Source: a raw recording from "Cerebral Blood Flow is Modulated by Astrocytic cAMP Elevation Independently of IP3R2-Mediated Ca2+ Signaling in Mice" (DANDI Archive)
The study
The authors ask whether a rise in cAMP in mouse cortical astrocytes, the cells that wrap brain vessels, changes vessel diameter, and whether this needs calcium release through IP3R2. bPAC, a bacterial enzyme that makes cAMP under blue light, was expressed in astrocytes by AAV. Control and IP3R2-knockout mice, startle and whisker stimulation serve as comparisons.

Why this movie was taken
It is one of many recordings, made to follow astrocyte calcium around bPAC activation; it was not chosen for what it shows. An awake male bPAC mouse (C57BL/6j, about 10 weeks) is filmed from above over somatosensory cortex with a one-photon macroscope. Left: fluorescence of a red astrocytic calcium indicator (brighter when calcium rises); vessels are dark and single cells are not resolved. Right: smoothed change from the first 14 s (mid-grey none, white brighter, black dimmer; full range ±91.1%, so small changes look faint). Clip 0 to 89.4 s, 150 frames, 0.6 s apart, each averaging 3 raw frames; an excerpt of a longer recording. A blue pulse is expected at about 14 s, but its time is not stored or clearly visible. Blood volume, movement and bleaching also alter brightness; motion and bleaching are uncorrected. Scale not recorded.

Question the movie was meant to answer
Does the astrocyte calcium signal change around the expected light pulse, and if so when, where and in which direction?

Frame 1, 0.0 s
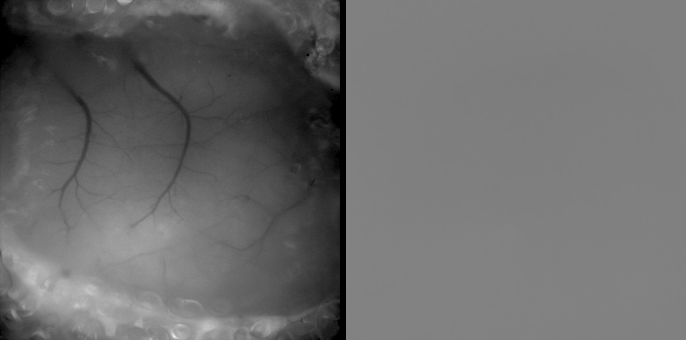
Astrocytes in the somatosensory cortex of an awake mouse are at rest here, before the expected blue pulse. The change map is almost uniformly neutral, so no region stands apart from its own baseline, although the first 14 s also define that baseline.

Astrocytes tile the cortex, contact synapses with fine processes and wrap vessels with endfeet. From other work, noradrenaline and other transmitters acting on Gq-coupled receptors make them release calcium from the endoplasmic reticulum, largely through IP3R2, and gap junctions couple them into networks. Here their pooled indicator signal forms a continuous glow, stronger toward one margin of the window, which could reflect uneven expression or illumination as much as calcium. Surface vessels cut through it as dark branching trees because blood carries no indicator and haemoglobin absorbs light. The two thick trunks that gather side branches are probably veins; the thinner, paler vessels may include arterioles, but one frame cannot settle this.

Blue light should drive bPAC to make cAMP inside the astrocytes, bypassing their receptors. The test is whether cAMP then raises or lowers calcium in this animal, whose IP3R2 is presumably intact. Because blood volume also alters brightness, a vessel response could mimic or mask a calcium change.

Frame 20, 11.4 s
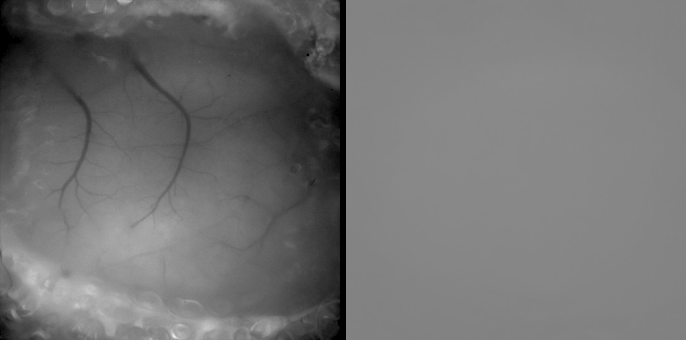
Astrocytes across the exposed cortex probably begin a shared calcium rise here. Their pooled signal stays at baseline through about 9 s, then builds over some 2 s, and by 11.4 s stands 5–7% above baseline over nearly the whole cortex, with the margins gaining less than half as much. No focus or travelling front is resolved, so the cells appear to respond together, which favours a widely delivered trigger over slow spread through gap junctions.

The rise precedes the expected pulse, and it has neither the abrupt onset nor the strong gain at the margins that blue light leaking into the camera produces in other recordings of the study, so bPAC is an unlikely cause. A spontaneous arousal or movement event is more likely: in other awake-mouse work, noradrenaline signalling and astrocyte calcium rise with running and startle (PMC9352348), and other mice in this dataset show similar rises before their pulse. The main vessels keep their course and calibre; added blood would normally darken the tissue, so dilation is an unlikely cause.

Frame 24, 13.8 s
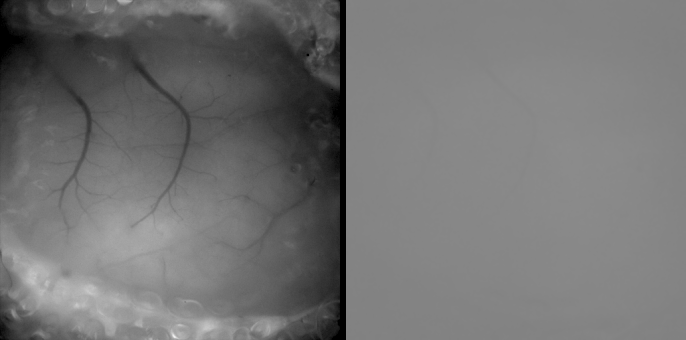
The astrocytes' modest shared brightening persists without growing: it tops out near 12 s, about 7% above baseline, then sags by only a point or so. It is no longer spread the same way, because astrocytes on the far side of the second trunk now stand highest while those around the upstream trunks have slipped back. A plateau of about 2 s fits a brief, shared calcium rise in the network.

The new event is vascular. From about 12.6 s the two thick trunks, probably veins, emerge in the change map as faint dark lines, and vessels of every size stand out from the tissue about 10% more strongly than before. None of them widens or narrows, and the brain does not shift sideways. Refocusing would have narrowed the finest vessels most, so it is an unlikely cause. The blood probably absorbs more light relative to its surroundings, or the tissue beside it glows more; a change in blood content or oxygenation during arousal could do this, but the animal's behaviour is not visible. No distinct response to bPAC activation can be identified yet.

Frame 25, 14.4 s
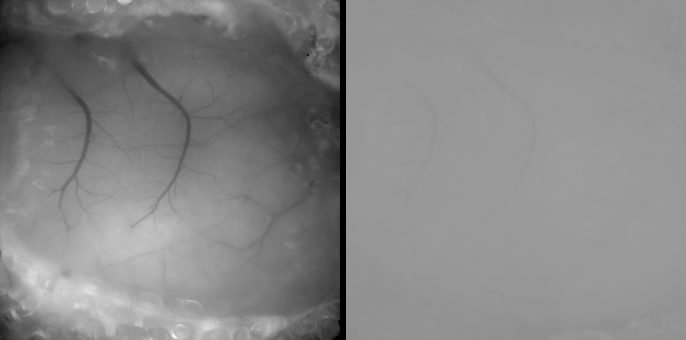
The astrocytes are receiving their blue light now, so bPAC should be starting to make cAMP, but no calcium step can yet be read. The change map jumps from about 6% to 17–18% above baseline within 0.6 s, yet the margins of the window outside the responding cortex gain as much as the cortex itself. That even, instantaneous flash matches the leak of a 1 s blue pulse into the camera in other recordings of this study, including a control mouse, where it falls at 14.2–15.2 s. The pulse in this animal therefore probably starts at the expected time.

Any calcium response hidden under the flash is small. bPAC must first make cAMP, and cAMP must then act on release channels, so a delay of a second or so would be reasonable.

The two trunks look darker than the tissue in the change map because they gain less of the leaked light, probably since haemoglobin absorbs it. Their calibre is unchanged, so this is not a vessel response.

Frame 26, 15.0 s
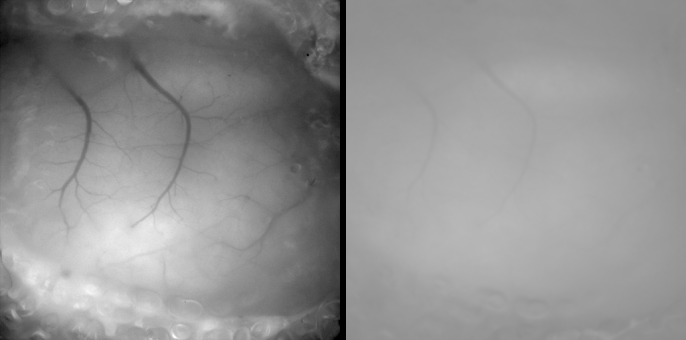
The astrocytes' calcium now begins to surge, within about a second of the blue pulse starting. The change map reaches roughly 30% above baseline over the cortex. Leaked blue light still accounts for about 8 points, as the margins show by not brightening further, so the cells themselves have added roughly 15 points to their level at 13.8 s.

The cortex downstream of the trunks is already brightest, near 38%, and an elongated patch beside the upstream part of the second trunk stands about 7 points above its immediate surroundings, near 30%. Both appear in place within tissue that is already brightening, with no front tracked into or out of them. Denser expression, stronger bPAC drive or a steeper local calcium response could explain the difference. In other cells, cAMP and protein kinase A make IP3R2 release more calcium for a given IP3 signal (PMC5471599), so cAMP could act within this time; arousal at the same moment is the alternative.

The trunks gain less than the tissue beside them and keep their calibre, so no vessel response is visible yet.

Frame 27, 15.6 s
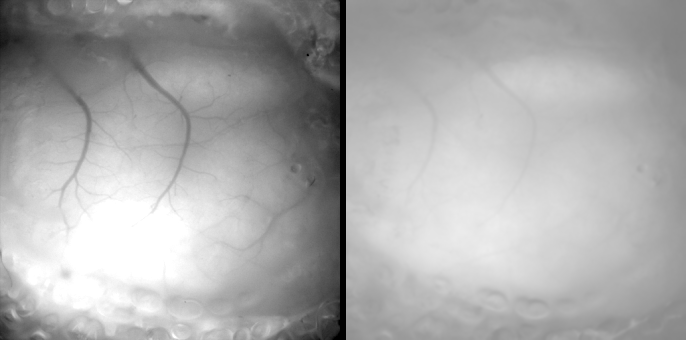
The astrocytes' shared calcium rise accelerates into a large, cortex-wide surge. The change map climbs from about 29% to 53% above baseline on average, and the blue flash has now ended, so the true calcium step is larger still, around 30 points in 0.6 s. Astrocytes downstream reach about 74%, those between the trunks about 63% and the upstream patch about 53%, while the rim lags at 20–25%. All these regions pass half their eventual peak within about 0.2 s of one another, so astrocytes answer one shared trigger with different strengths rather than passing a wave outward.

A signal that keeps building after the light is off cannot be stray blue light. It fits calcium release from internal stores, where released calcium can promote further release through IP3R2. That mechanism is a guess; the timing fits bPAC-made cAMP, and arousal-driven noradrenaline could add to it.

The trunks keep their calibre. Their terminal branches vanish only where the raw image saturates, so this is not evidence of constriction.

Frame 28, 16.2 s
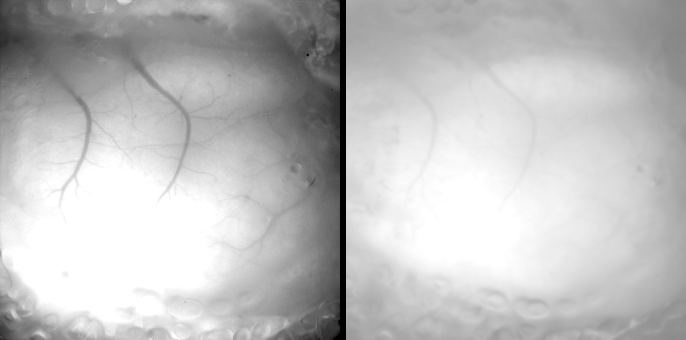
The astrocytes' calcium surge is still climbing, and its strongest part remains around the downstream ends of both trunks. The change map there reaches the top of its range, roughly 90% above baseline. The cortex between the trunks is near 83%, the upstream patch near 69%, and the cortex as a whole averages about 71%. The display clips in the brightest area, so neither the true peak nor any slowing can be read there.

The astrocytes downstream also had the brightest resting signal. Dense indicator expression would make fixed background a smaller share of their light and enlarge their fractional rise; denser bPAC or stronger calcium release could do the same. The upstream patch was not bright at rest, yet it still rises above its own surroundings, so it probably reflects a local difference in drive or response. No front connects the two.

The trunks keep their calibre where visible. The rise continues for about a second after the pulse, as expected if cAMP outlasts the light, though arousal could still contribute.

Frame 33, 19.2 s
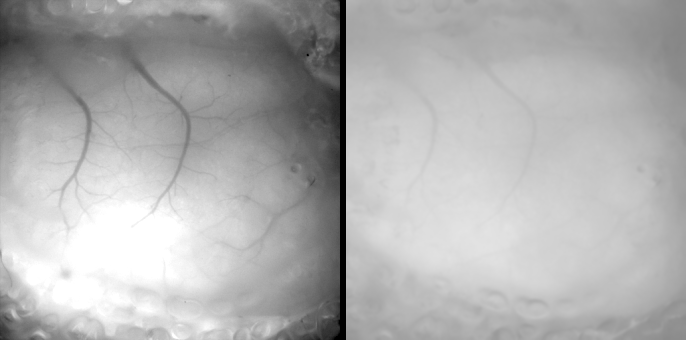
The astrocytes' calcium surge peaks at about 16.8 s, roughly 1.6 s after the blue pulse ends, and then starts to recover across the whole cortex. The change map averages about 76% above baseline at the peak, clipping at the top of its range downstream and reaching about 70–75% in the upstream patch. It then falls frame by frame to about 53% on average by 19.2 s, still 68% downstream and 45% in the patch. All regions fade in place, so the cells recover together, as they rose, without a visible front.

Pumps are probably returning calcium to the stores and out of the cells while release wanes. This graded fall begins well after the light is off, and bleaching alone would not reverse so fast. Added blood could contribute some darkening. If bPAC was the trigger, cAMP may still be high, because calcium can fall before cAMP does.

The trunks keep their calibre, and their terminal branches reappear only because saturation recedes, so neither dilation nor constriction is shown.

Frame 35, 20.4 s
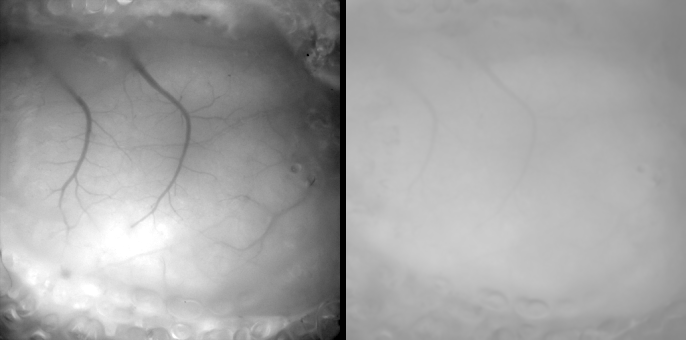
The astrocytes keep clearing calcium across the whole cortex, and the population has now lost about half of its surge. The change map falls from about 53% to 41% above baseline on average in 1.2 s, mostly in the first half of that interval, so the decay is already starting to slow. The astrocytes downstream remain highest, near 53%, with about 44% between the trunks and 35% in the upstream patch. Because every region keeps much the same share of its own peak, pumps are probably working in all cells at once as store release wanes, rather than calcium draining from one region into another. The indicator's own unbinding kinetics may slow the visible fall.

The trunks' dark outlines in the map fade along with the astrocyte signal, and their calibre holds. That supports the idea that these outlines arise mainly because vessels gain less light than the tissue. A fine vessel crossing the brightest area reappears only as saturation recedes.

The signal is still well above baseline, so it remains open whether the cells will return to rest, settle at a raised level or undershoot.

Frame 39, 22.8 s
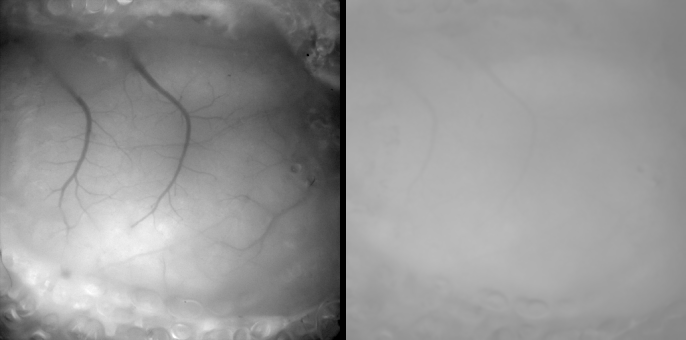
The astrocytes keep lowering their calcium together, but recovery is slowing: the change map falls from about 40% to 30% above baseline in 2.4 s, whereas a similar loss took about half as long just before. Slowing as the excess shrinks is what pumps would produce, since extrusion and store refilling weaken as calcium nears rest. The indicator's unbinding could give a similar curve, and so could a little continuing release.

Astrocytes downstream of the trunks still hold the most signal, near 40%, and the patch beside the second trunk's upstream part stands about 5 points above its immediate neighbours, near 27%. Local differences have shrunk but not vanished. Because both fade in place, the differences probably belong to the astrocytes there, such as expression or drive, rather than to a moving wave.

The trunks hold their calibre, and their faint outlines weaken further along with the astrocyte signal. No second rise appears, so any cAMP still present is not producing another visible calcium surge.

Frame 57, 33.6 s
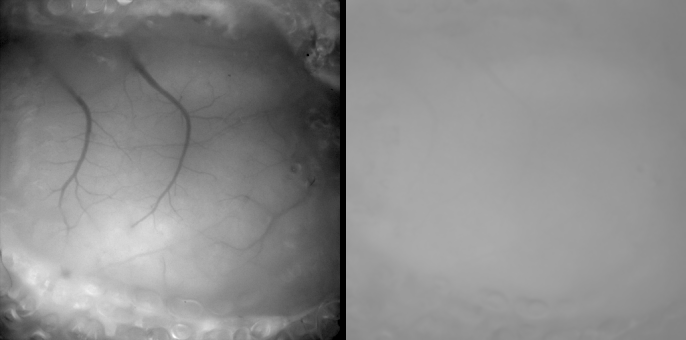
The astrocytes stop recovering quickly and hold a small, cortex-wide calcium elevation. The change map stays between about 25 and 31% above baseline until 31 s, with slight shared ripples, the clearest a rise of about 5 points peaking at 30.6 s, and then drops to about 22% by 33.6 s.

Extrapolating the earlier decay would bring the cells close to rest by now, so weakening pumps alone, as I suggested at 22.8 s, probably do not explain this tail. Continued low-level store release or calcium entry could balance extrusion, and lingering cAMP or arousal could sustain either. Bleaching would lower the signal, but less blood in the tissue could raise it. Some red calcium indicators also brighten under blue light without calcium (PMC4846379), but in a control mouse given the same pulse the remaining 2–3% faded within a few seconds, so photoactivation probably contributes little.

The highest signal remains downstream, near 30%, and no new focus appears. The trunks' outlines nearly vanish from the map while their calibre holds, so no vessel response is evident in them.

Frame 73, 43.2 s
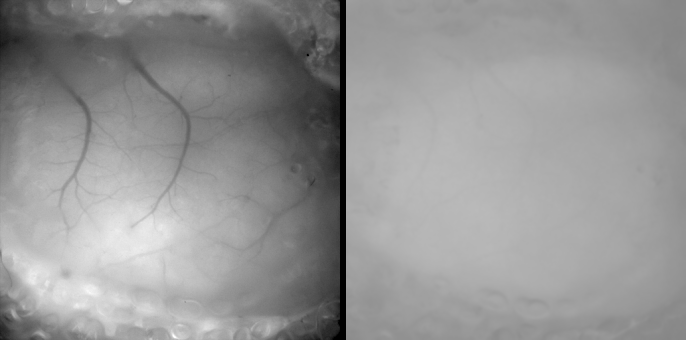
The astrocytes first hold their small, cortex-wide calcium elevation, then probably begin a second large shared rise. The change map stays near 20% above baseline through 41.4 s, then brightens to about 32% by 43.2 s, and nearer 38% between the trunks and downstream, while the rim gains less. Astrocytes around the upstream trunks start perhaps 0.2–0.3 s ahead of those on the far side of the second trunk; the lag is too short to establish a travelling front.

This rise comes nearly 30 s after the pulse, so bPAC activation alone does not easily explain its onset. A spontaneous arousal releasing noradrenaline is a reasonable guess, perhaps acting on cells still primed by cAMP; the control mouse also shows a shared rise, of about 9%, long after its pulse. Behaviour is unseen. There is no even flash like that of the blue pulse, so stray light is unlikely.

The first trunk and a thin vessel between the trunks now show as faint dark lines in the map. Arteriolar dilation could darken the thin vessel, but weaker signal gain or slight movement could too; neither trunk clearly changes calibre.

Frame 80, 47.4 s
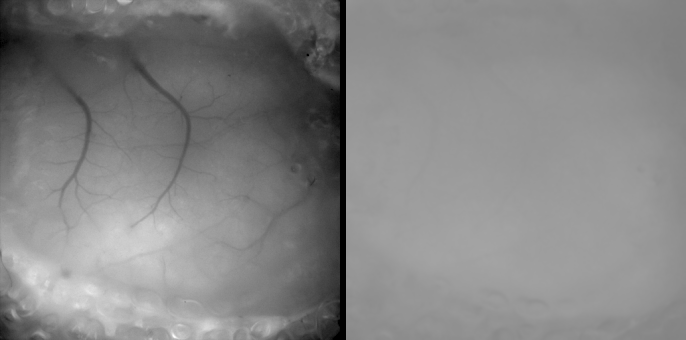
The astrocytes' second large shared rise is brief. It tops out at about 44.4–45.0 s, roughly 38% above baseline, then falls to about 18% by 47.4 s, slightly below the level that preceded it. It is about half the height of the first surge. Astrocytes on the far side of the second trunk peak and fade about half a second after those between and upstream of the trunks, so the response is shared but not perfectly synchronous. A short pulse of noradrenaline during arousal could produce this, though behaviour remains unseen.

The fall quickens after about 45.6 s, whereas pumps alone should slow as calcium nears rest. Added blood absorbing light may therefore contribute to the darkening. The patch beside the second trunk's upstream part dims until it barely stands out from its neighbours, while the downstream cortex stays brighter.

The first trunk's dark profile broadens by about 5% around 45.0–45.6 s and then begins to narrow again; the second changes only about half as much. The broadening did not accompany the larger first surge, so a slight venous widening is possible, but at this size a change in tissue glow or focus cannot be excluded.

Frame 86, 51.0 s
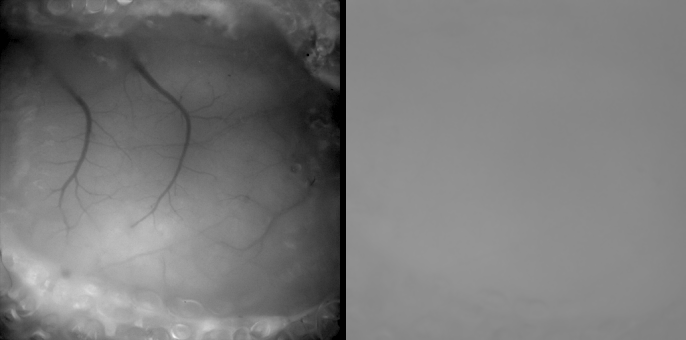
The astrocytes give up most of the calcium elevation they had held since the first surge. The change map falls from about 18% to about 9–10% above baseline, clearly below the roughly 20% plateau before the second rise, and the fall slows after about 48 s. Pumps nearing resting calcium would produce that slowing.

The loss of the plateau suggests that whatever sustained it, perhaps low-level store release or calcium entry, has weakened. Stores partly emptied by the second rise could release less, or cAMP and arousal may have waned; these are guesses. A smoothly reversing photoactivated indicator would not easily explain a plateau that drops soon after a second rise, but delayed blood inflow or bleaching could add to the dimming.

The fall remains shared, without a front. Astrocytes near the upstream rim are almost at baseline, while those downstream stay raised at about 14%. The trunks' outlines disappear from the map. The first trunk remains about 2% wider than before the second rise and the second trunk is unchanged, too little to show a vessel response.

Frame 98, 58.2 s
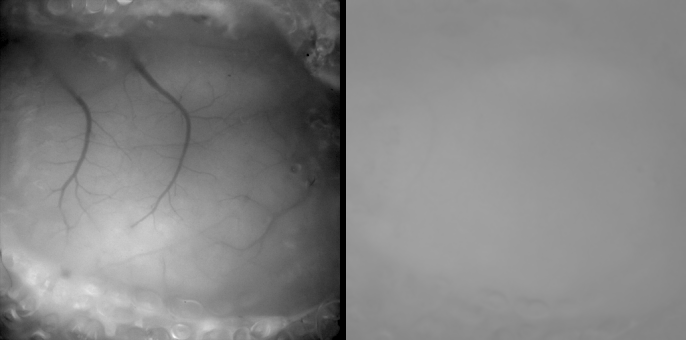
The astrocytes stop losing calcium at about 52 s and then regain a modest, shared elevation. The change map bottoms out near 7–8% above baseline, creeps up to about 12–14% by 54.6 s, sags slightly, then climbs to very roughly 18–20% by 58.2 s. Most of the cortex between the trunks and beyond them brightens together while the rim lags, and no front is resolved.

A weak, uneven recovery like this could be small pulses of noradrenaline triggering further store release, or the network's ordinary spontaneous activity; bPAC-made cAMP might make the cells more excitable, but nothing here shows it. The return to roughly the earlier plateau weakens my 51.0 s guess that sustained release or entry had simply waned, and bleaching cannot reverse. The dip may instead have been partly extra blood absorbing light after the second rise, now draining away. Neither trunk clearly changes calibre, although volume changes in unresolved capillaries would not show.

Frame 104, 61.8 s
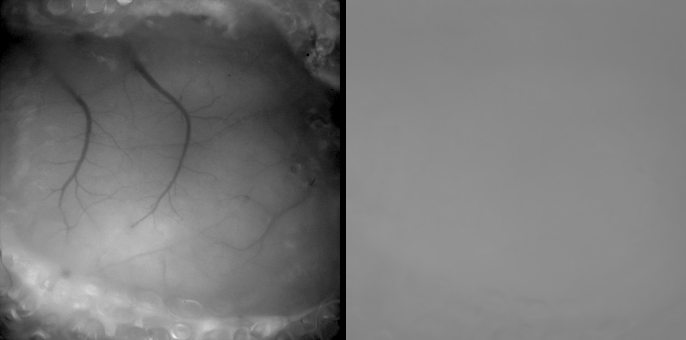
The astrocytes turn their regained elevation into a third brief, shared calcium rise and then lose most of it. The change map tops out at about 58.8–59.4 s, very roughly 22–25% above baseline, then falls to about 8% by 61.8 s, fastest between 59.4 and 60.6 s. The whole cortex dims in place with no front, and the upstream margin ends nearest baseline.

I read the 58.2 s level as a return toward the earlier plateau; it now looks like the upstroke of a transient, so sustained release or entry may indeed have waned. Repeated small rises, this one about 15 s after the second, fit intermittent noradrenaline release or spontaneous network activity better than one pulse of cAMP, though cAMP could still raise excitability.

As after the second rise, the fall is quick for pumps working near rest, so blood entering the tissue or slight movement may add darkening. Neither trunk clearly changes calibre.

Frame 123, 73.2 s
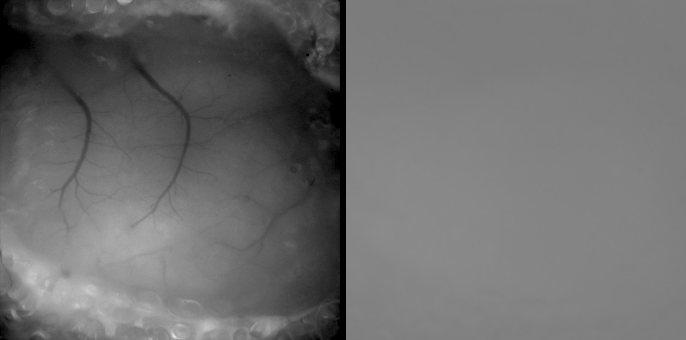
The astrocytes come almost back to rest, make another, weaker shared calcium rise, and return again. The change map falls from about 8% to roughly 2% above baseline by 65.4 s, climbs to about 10% at 69.0 s, with nearly 15% downstream, then drops to about 3% by 73.2 s. The rise is clearest between the trunks and downstream, while the upstream margin stays near or slightly below baseline; no front is resolved.

The larger rises since the pulse have been shrinking, and the level between them has sunk from about 20% to near zero. That favours intermittent noradrenaline or spontaneous activity over a fading sustained release; fading cAMP or less-filled stores could explain the weakening. A mouse from the control group makes similar isolated rises, so they do not need bPAC. The near-baseline troughs argue against much lasting photoactivated indicator, although bleaching may exaggerate the recovery. At this amplitude, blood volume could account for much of the change. Neither trunk clearly changes calibre.

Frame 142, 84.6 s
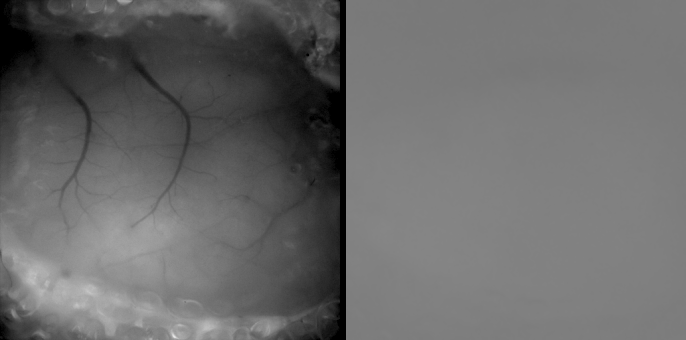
The astrocytes stay close to resting calcium, and no further large shared rise appears. The change map holds within about 3% of baseline with ripples of 2 points or so, settling from about 3% toward zero over most of the cortex. Pumps and leak are probably near balance again, with arousal-linked noradrenaline release low or the cells less responsive after repeated store release. If cAMP is still raised, it is not visibly holding calcium up. The longer quiet stretch supports my view that the later rises were intermittent events rather than a sustained response to the pulse.

From about 75 s the whole upstream cortex, including the patch beside the second trunk and the margin beyond it, lies slightly below baseline, reaching about -4% by 84.6 s. A calcium undershoot is possible, but the dimming is broad and slow and includes the margin, so bleaching or more blood explains it at least as well. Cortex downstream remains about 2% above baseline. Neither trunk clearly changes calibre.

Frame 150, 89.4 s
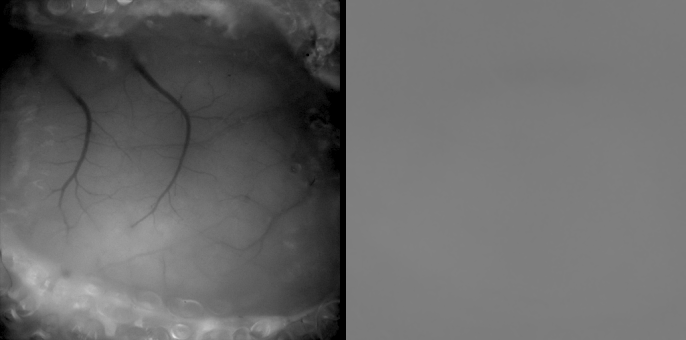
The astrocytes remain at resting calcium to the end of the clip, with no further large shared rise. The change map drifts down by about 2 points, leaving most of the cortex at or just below baseline. The upstream dimming deepens slightly in place, to about -5 or -6% in the patch beside the second trunk and nearly as much toward the margin. A dimming that slow and broad fits bleaching at least as well as the calcium undershoot I offered at 84.6 s. Neither trunk clearly changes calibre.

Over the whole clip, the astrocyte calcium signal rises strongly and almost everywhere within about a second of the blue pulse, whose leaked light shows at 14.4 and 15.0 s, peaks near 16.8 s, then recovers through smaller rises to rest. The timing fits bPAC-made cAMP promoting store release. In a control mouse the same pulse left only 2–3% once the flash ended, which makes light itself or a startle an unlikely main cause, though it is one animal and the small rise at 11.4 s shows that this mouse's astrocytes also rise spontaneously. IP3R2-knockout mice would test the calcium source.

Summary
Astrocytes tile the cortex and wrap its vessels. In other work, Gq-coupled receptors make them release stored calcium, largely through IP3R2; here blue light should make bPAC produce cAMP inside them. Their pooled calcium signal rests near baseline until about 9 s and makes a small spontaneous rise of about 7% by 12 s. An even flash at 14.4–15.0 s is blue light leaking into the camera and places the pulse at about 14.2–15.2 s. From 15.0 s the astrocytes' own signal surges, strongest downstream of the trunks, and peaks near 16.8 s at about 76% above baseline on average, more where the map clips. All regions reach half their peak within about 0.2 s, so a shared trigger is likely. The cells lose about half the surge by 20.4 s, probably by pumping calcium out and back into stores, then hold 20–30% until about 41 s. Smaller shared rises peak near 44.4, 58.8 and 69.0 s, with minor ones between. By 84.6–89.4 s the signal is close to baseline. The trunks, probably veins, keep their calibre apart from a possible 5% broadening of the first near 45 s.

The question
The movie answers the descriptive question clearly and the causal one partly. The astrocyte calcium signal rises strongly just after the pulse begins, across nearly the whole cortex and less at the rim. The step at 14.4 s is mostly leaked light, since the margins gain as much as the cortex; frames from 15.0 to 16.8 s show the calcium rise, which keeps building after the light is off, 19.2 to 22.8 s the recovery, and 84.6 to 89.4 s the return to baseline without a clear calcium undershoot. In a control mouse the same flash leaves only 2–3%, while four other bPAC recordings, one from this animal, also surge after it. That favours bPAC over light artefact or startle, but a single control cannot exclude arousal, and blood volume may alter the size. This recording cannot show dependence on cAMP or IP3R2; in other cells cAMP does enhance IP3R2 release (PMC5471599).

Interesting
1. An elongated patch beside the upstream part of the second trunk stands out from its surroundings in the surge, by about 7 points at 15.0 s, and again in the second rise, although cortex downstream is brighter and just as early. The whole upstream cortex, patch included, ends a few percent below baseline. The patch could have stronger bPAC drive or noradrenergic input. I am fairly sure of the local contrast, unsure of its cause. Repeated pulses, then staining the site for bPAC and indicator, would test it.

2. Later rises of about 19, 12 and 8 points (44.4, 58.8 and 69.0 s) shrink with time, with weaker ones at 30.6 and 54.6 s. In the second, astrocytes across the second trunk peak about half a second late, a lag not seen at the peak of the surge. The control mouse makes isolated rises of 7–9%, so intermittent arousal is the likelier source, perhaps acting on less-filled stores. The rises are fairly certain, the trend tentative. Pupil and movement tracking and adrenergic blockers would help.

3. The 20–30% plateau drops soon after the second rise, to 9–10% by 51.0 s, and the first trunk broadens by about 5% near 45 s. Astrocytes may have lost a sustained release or entry, or added blood may have darkened the tissue. Confidence is low. Simultaneous haemoglobin imaging and blocking calcium entry would help.

